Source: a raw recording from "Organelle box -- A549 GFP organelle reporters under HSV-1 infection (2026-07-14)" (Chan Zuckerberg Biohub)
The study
Live A549 human lung adenocarcinoma cells, each well carrying one GFP-tagged organelle marker, are left uninfected or given mCherry-tagged herpes simplex virus 1 (HSV-1) at MOI 3 and imaged on a spinning-disk confocal.

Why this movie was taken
It is one of 32 infected fields (wells C1, D1) filmed with this marker, alongside 16 uninfected control fields (A1, B1). The collection follows organelles with and without infection; nobody chose this field for what it shows, and it may be uneventful. Four panels show the same field: top left, GFP-tagged NCLN, a marker for endoplasmic reticulum (maximum projection, which may not span the cells' whole depth); top right, label-free phase, one plane; bottom left, the virus's mCherry, which fills infected cells, one plane; bottom right, Hoechst (DNA), one plane. There are 7 frames, at 0, 3, 6, 9, 12, 15 and 18 h after virus was added; 0.351 µm per pixel. Cells can move, divide or detach unseen between frames. Contrast is fixed, with gamma 0.7 on fluorescence, and the brightest parts can saturate. Bleaching, drift and focus are not corrected.

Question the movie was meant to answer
Do the ER marker, cell shape, nuclei and viral mCherry signal change over 18 h after HSV-1 is added, and if so when and in which cells?

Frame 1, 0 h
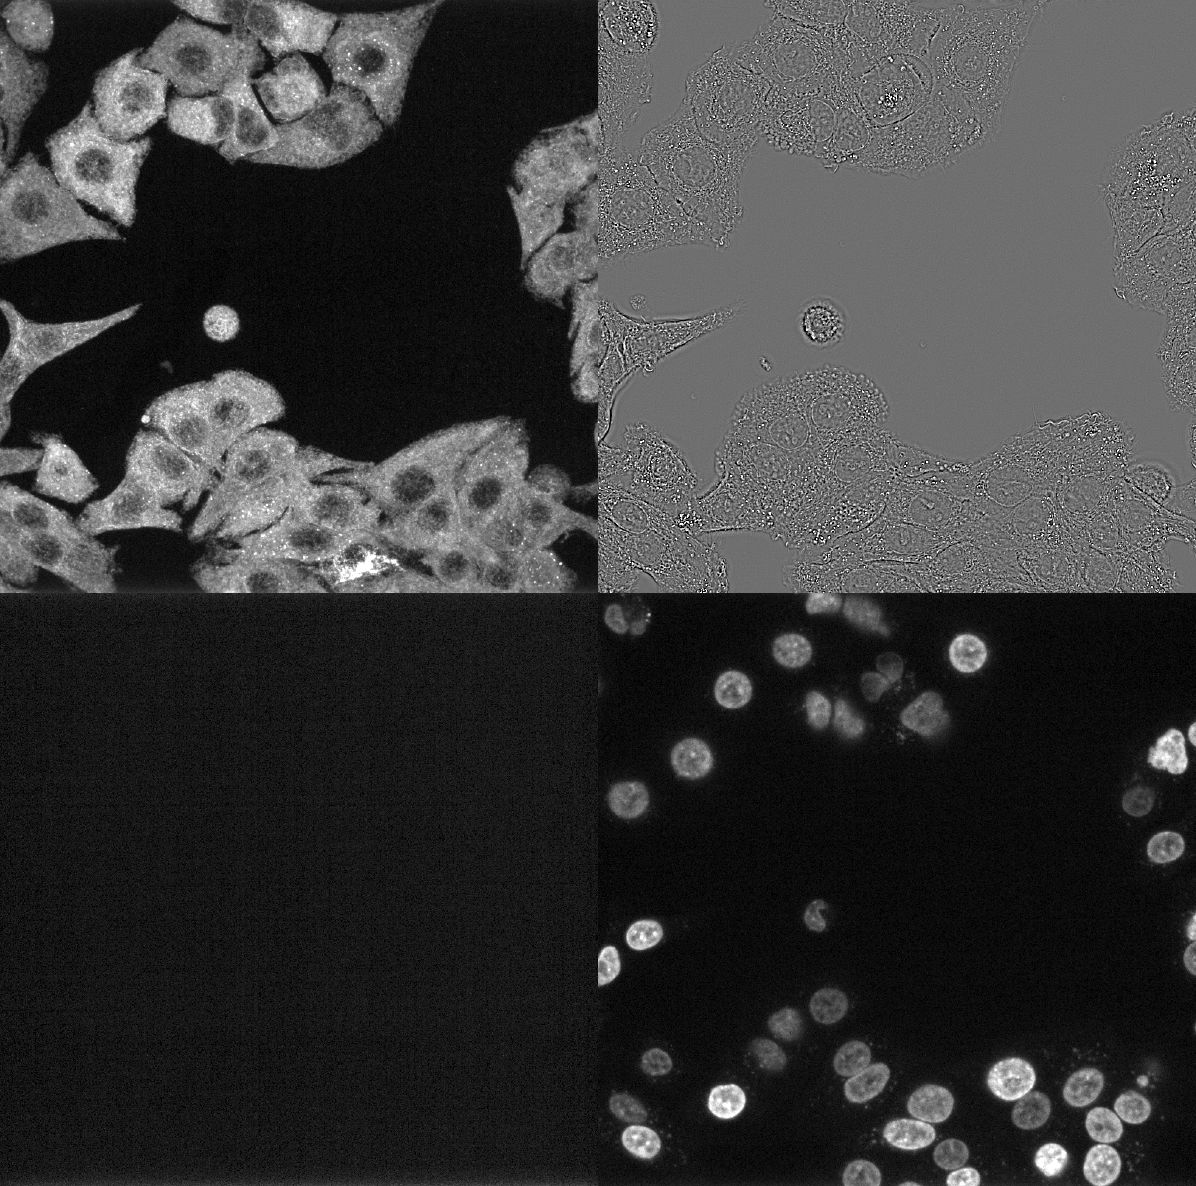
These A549 lung epithelial cells carry GFP on NCLN (nicalin), an ER membrane protein. Other work places nicalin with NOMO and TMEM147 at the translocon, where ribosomes insert multi-spanning membrane proteins. The ER is continuous with the nuclear envelope, and HSV-1 exploits both: its capsids assemble in the nucleus and bud through the envelope, while its glycoproteins are made at the ER. The experiment asks whether that takeover reshapes the ER, nuclei and cell body once the viral genome is expressed. mCherry reports that expression, so it should lag behind entry.

At 0 h no cell shows mCherry above background, as expected before viral genes have been read out; this cannot tell us which cells have taken up virus. Most cells are spread and adherent in islands around a bare gap. NCLN fills their cytoplasm and is largely excluded from the nuclei, with scattered bright puncta in some cells. Most nuclei are smooth and round to oval, with finely textured chromatin. Some cells already differ: one in the lower island has very bright, clumped NCLN, perhaps from overexpression or stress, and a lone rounded cell in the gap has a small, crescent-like nucleus and is probably dying or poorly attached. These abnormalities precede any viral expression.

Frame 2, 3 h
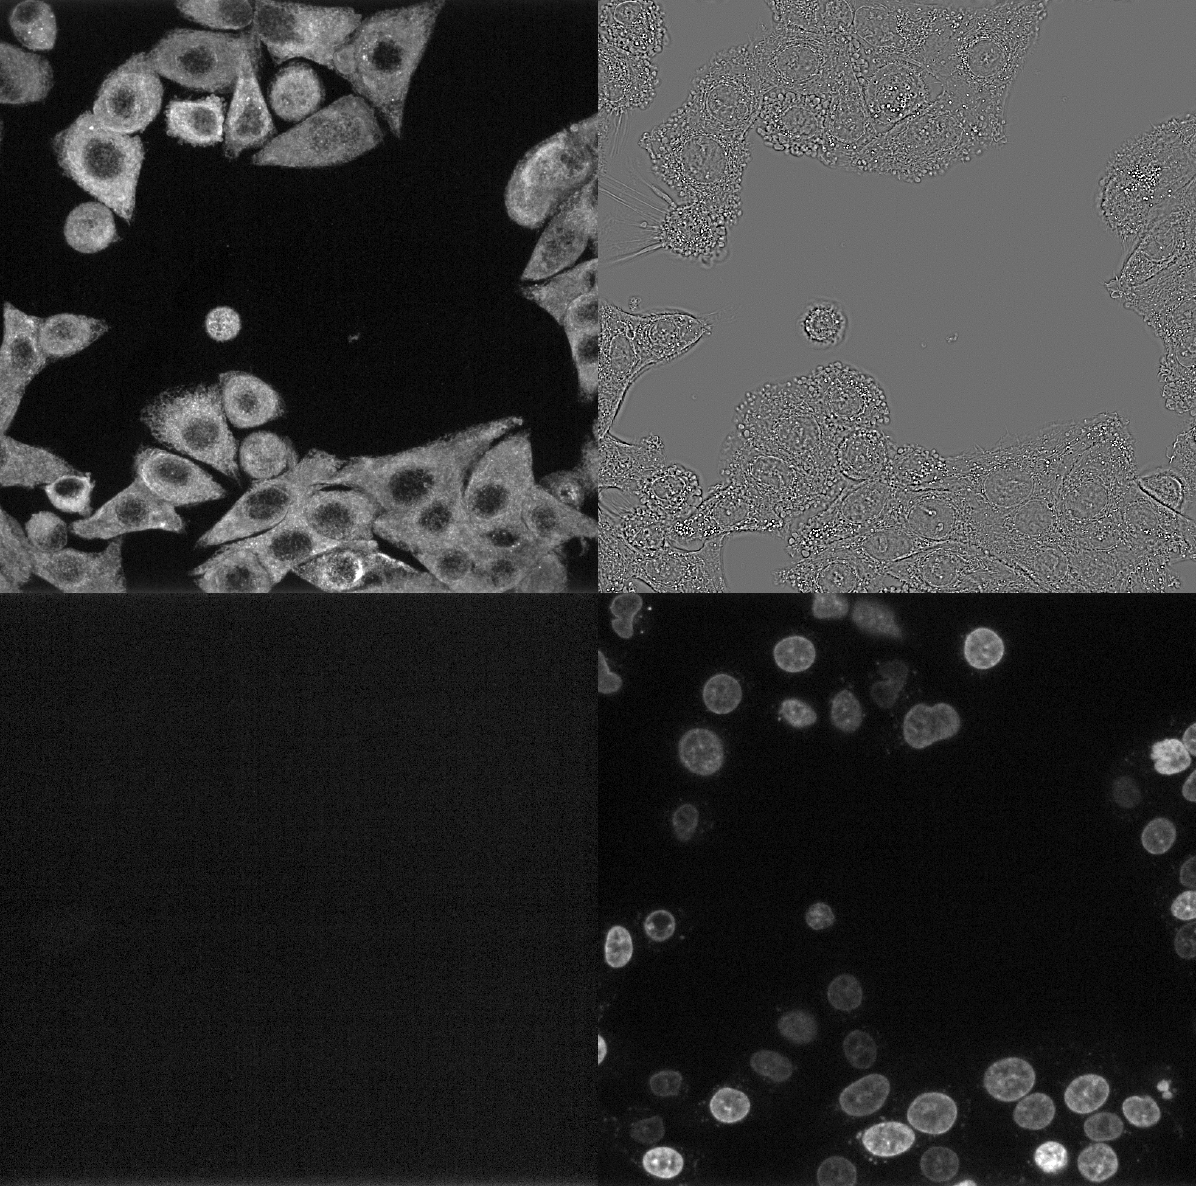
The cells are beginning to lose their spread shape before most show any viral mCherry. Several have pulled in their margins: a broad cell at the left edge of the gap has become a ball tethered by retraction fibres, a neighbour has shortened its long process into a spindle, and contacts in the lower island have opened. Phase shows beaded, bleb-like borders. The area covered by NCLN falls from about 48 to 44% of the field, whereas in two uninfected fields it grows, so general handling stress is an unlikely cause. The rounded cells with visible nuclei lack condensed mitotic chromosomes, so division is unlikely too. Probably adhesions and actin are being remodelled by incoming virus or the earliest viral genes.

Only the shortened spindle cell has mCherry just above the local background, absent from the same place at 0 h. Its Hoechst is also the most altered, lying at the nuclear rim around dark areas. In other HSV-1 work, enlarging replication compartments and peripheral chromatin appear from about 4 h (PMC6832731), so this cell is probably the furthest advanced, though focus could contribute in a single plane.

NCLN draws in with the cell bodies, leaving sharper dark nuclei, and the unusually bright lower cell or its neighbour now shows only a perinuclear crescent.

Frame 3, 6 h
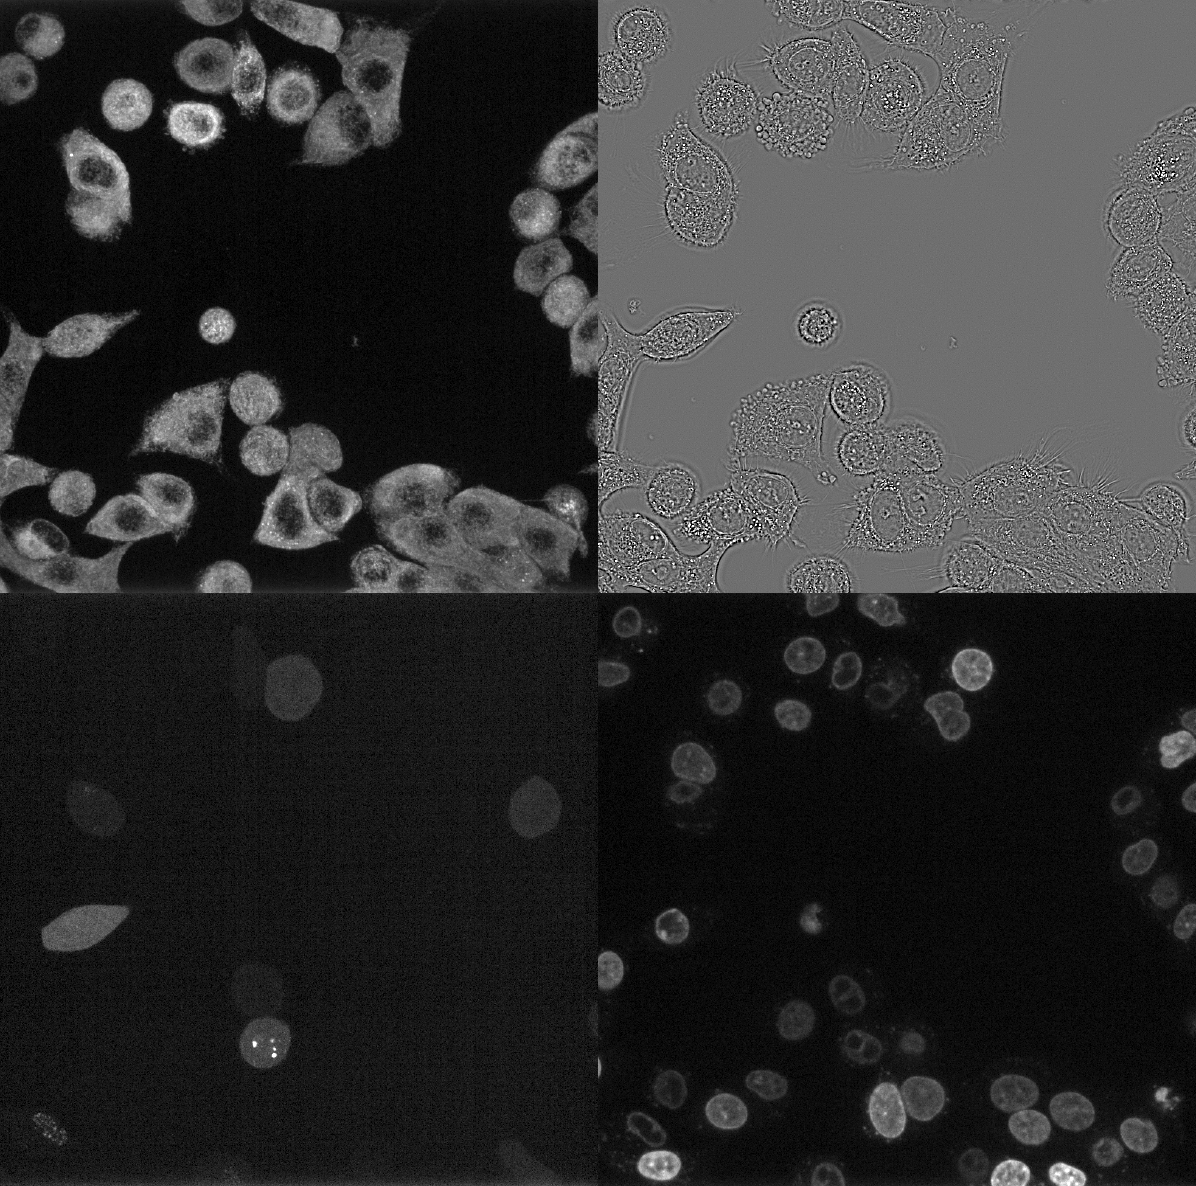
Viral gene expression has now become obvious, but only in a minority of cells and at very different levels. The spindle-shaped cell that was faint at 3 h, with its hollow nucleus, is now the brightest in diffuse mCherry, which supports viral replication compartments over a focus effect there. Several other mCherry-positive cells now also show Hoechst pushed to the nuclear rim around dark areas. mCherry is diffuse in most, but one rounded cell has a few intense spots over its nucleus, and a cell in the lower left, its chromatin also at the rim, has speckles confined to its nucleus. These are possibly sites of viral assembly or protein aggregates.

This is the interval of greatest retraction: the area covered by NCLN falls from about 44 to 33% of the field while two uninfected fields continue to spread. Retraction reaches further than mCherry, as the lower island has split and several mCherry-negative cells are round. Early infection below detection, or an effect of exposure to the virus, is therefore more likely than general stress. NCLN rounds up with these cells and obscures their nuclei, probably because the projection collapses thicker cells; the ER itself shows no clear reorganisation. The lone gap cell's DNA is now clumped without mCherry, suggesting death independent of detectable viral expression.

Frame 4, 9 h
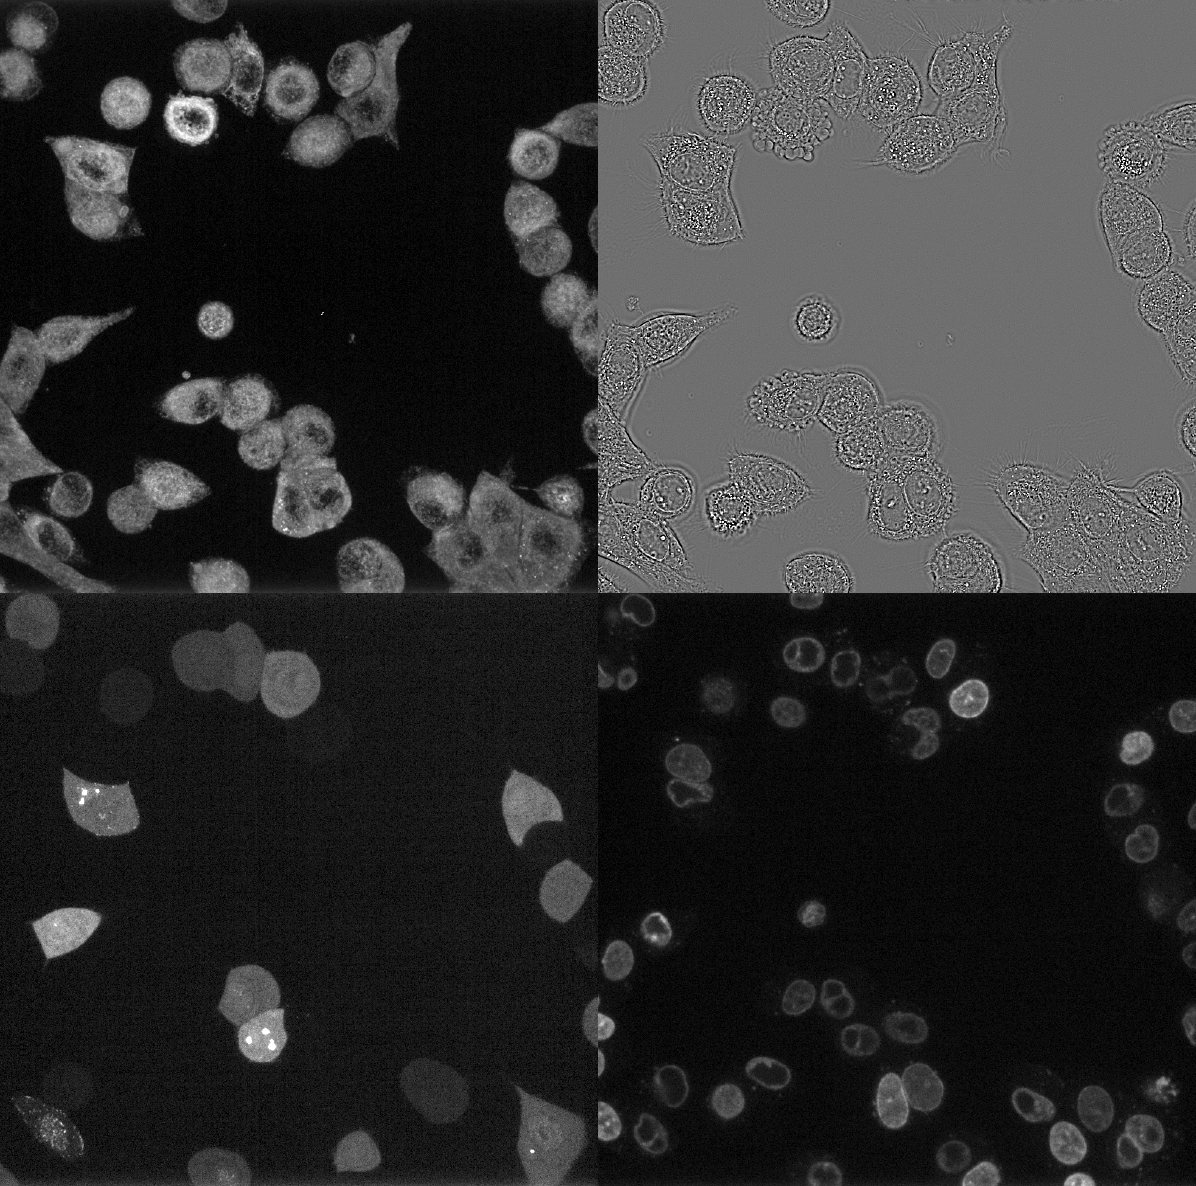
Viral gene expression is both spreading and intensifying: roughly twice as many cells as at 6 h now carry detectable mCherry, and most that were already positive are brighter. The wide range fits cells at different stages of infection rather than a synchronous one.

Nuclei are being remodelled alongside. More have Hoechst confined to the rim or split by a thin septum around dark areas, including in dim-mCherry cells such as one at the edge of the lower island, as expected if growing replication compartments displace chromatin. The central cell's intense spots have enlarged within its hollowed nucleus, and the lower cell of the upper-left pair has gained similar nuclear spots. The lower-left speckled cell now has puncta outside its nucleus too, possibly egressing particles, though aggregates remain possible.

Shape still does not track mCherry. The broad triangular cell has contracted and blebbed without mCherry, while a positive cell in the lower-right island stays spread and the upper-left pair has become more angular. NCLN mostly follows cell shape, with no consistent ER reorganisation.

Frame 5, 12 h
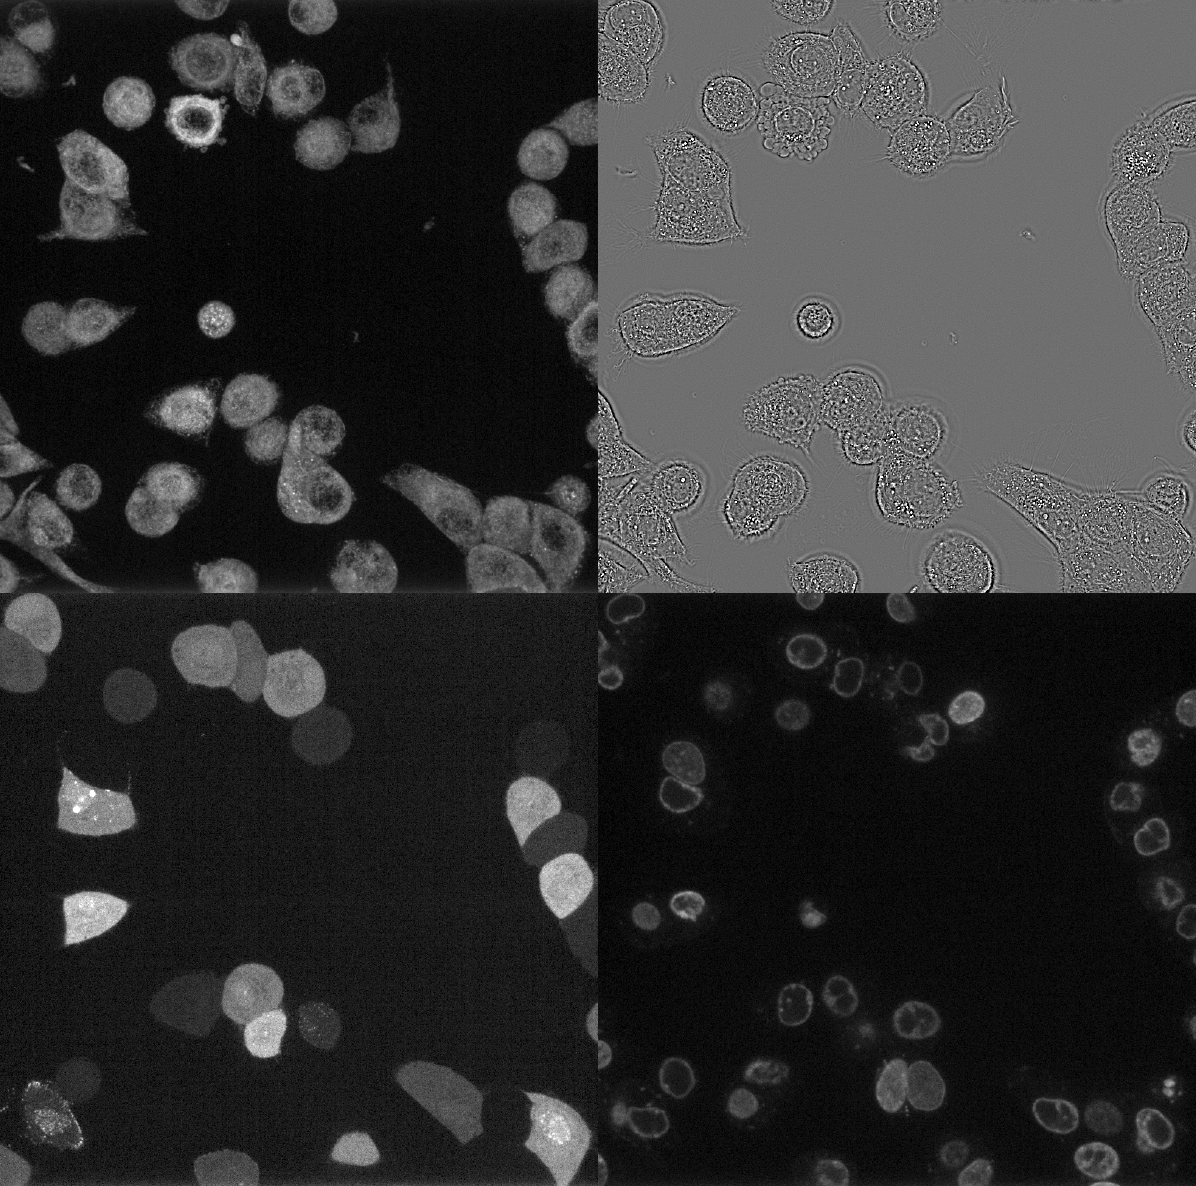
Infection is advancing within cells and becoming detectable in more of them. mCherry has brightened in most cells positive at 9 h, and several neighbours, including in the right-hand chain, have just crossed detection. New signal could mean slower primary infection or spread; these intervals cannot separate them.

Nuclear remodelling accompanies this rise. In the lower-right island, one positive cell's chromatin has moved to the rim while mCherry concentrates in spots over its nucleus, possibly viral assembly sites or aggregates. The blebbed cell at the left end of the central chain now has faint mCherry and a hollow nucleus, so contraction preceded detectable expression there. At the other end of that chain, a rounded cell without clear mCherry at 9 h has gained fine speckles over a weak diffuse signal, so puncta can appear at the onset of expression. The lower-left speckled cell's puncta now line its border, as egressing particles might, though aggregates remain possible. The central cell's large spots have faded, but its nucleus is out of focus.

NCLN still mainly follows rounding, without consistent ER reorganisation. A small mCherry-negative cell beside the lower-right island keeps the condensed, fragmented DNA it already had by 3 h; it is probably apoptotic, and its death began before mCherry was detectable in most cells.

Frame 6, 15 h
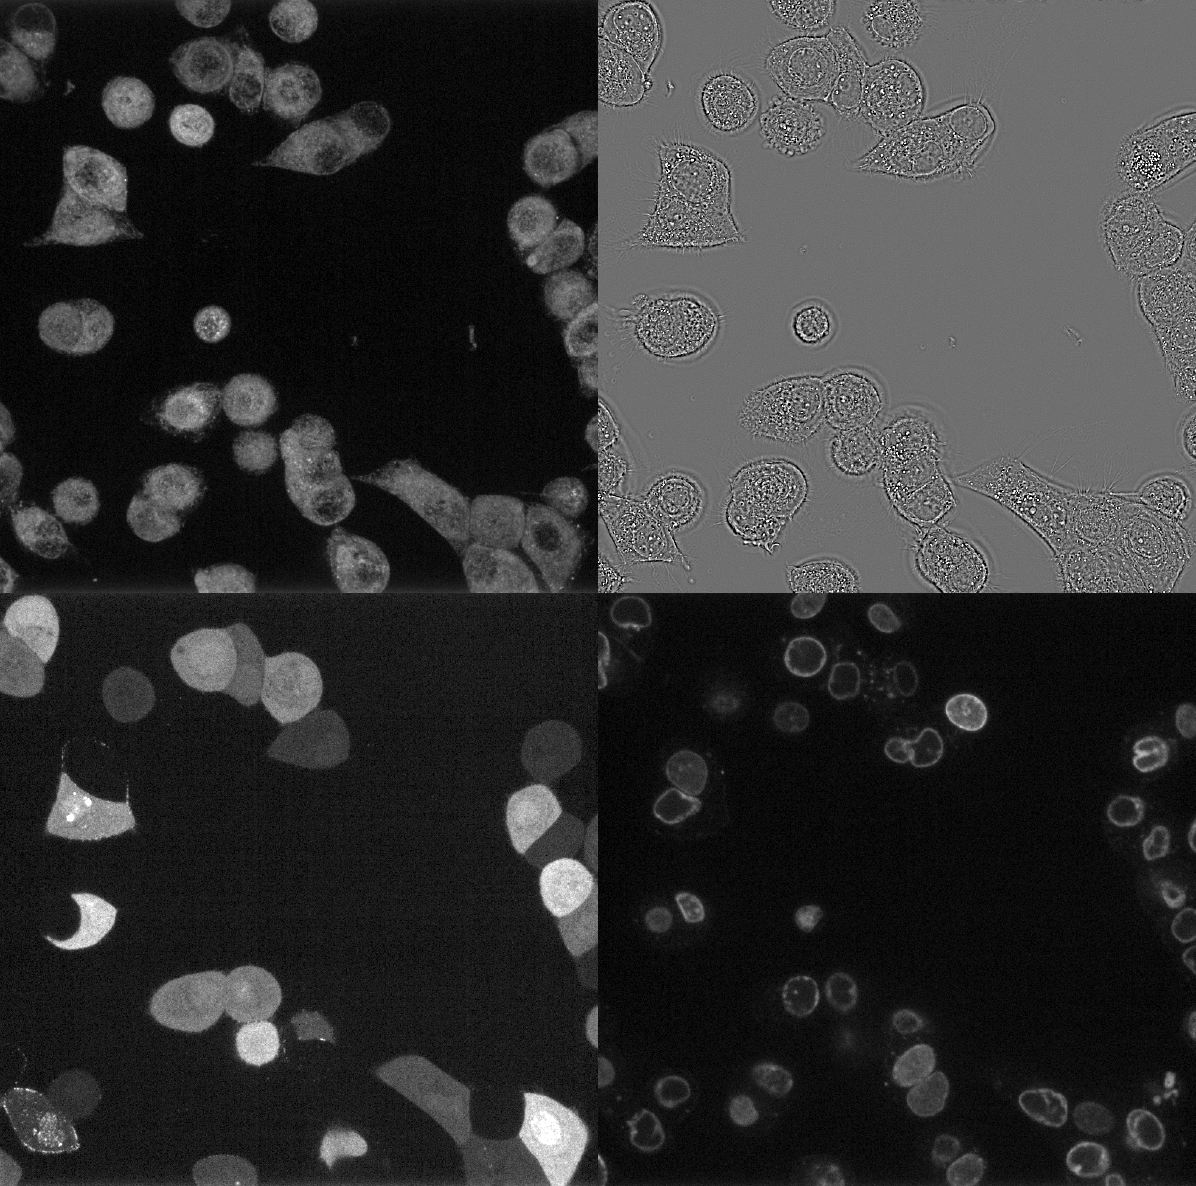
Late viral expression is now advancing cell by cell without visible cell fusion. The left cell of the central chain, barely positive at 12 h, has brightened sharply while its nucleus stays hollow, and a cell in the lower-right island has become faintly positive. The cell at the other end of the central chain has exchanged most of its speckles for diffuse mCherry, so a punctate start can lead to ordinary cell-filling expression. Sharp mCherry steps between touching cells argue against cytoplasmic mixing. The bright cell of the left-hand pair now curves around its negative partner without sharing signal.

mCherry puncta increasingly line cell borders and, in the upper-left pair, thin processes bordering the negative upper cell. Virions delivered to contacts could look like this, but membrane fragments or aggregates are alternatives. That upper cell keeps evenly textured chromatin.

Rounding can reverse: a dim-positive cell in the upper chain has spread into a teardrop despite its hollow nucleus. Nearby, the NCLN of a blebbing, mCherry-negative cell has drawn into a compact sphere, while phase still shows a blebbed border and its nucleus stays round without condensing; this gives no clear sign of death. NCLN again follows these shape changes, without consistent ER reorganisation.

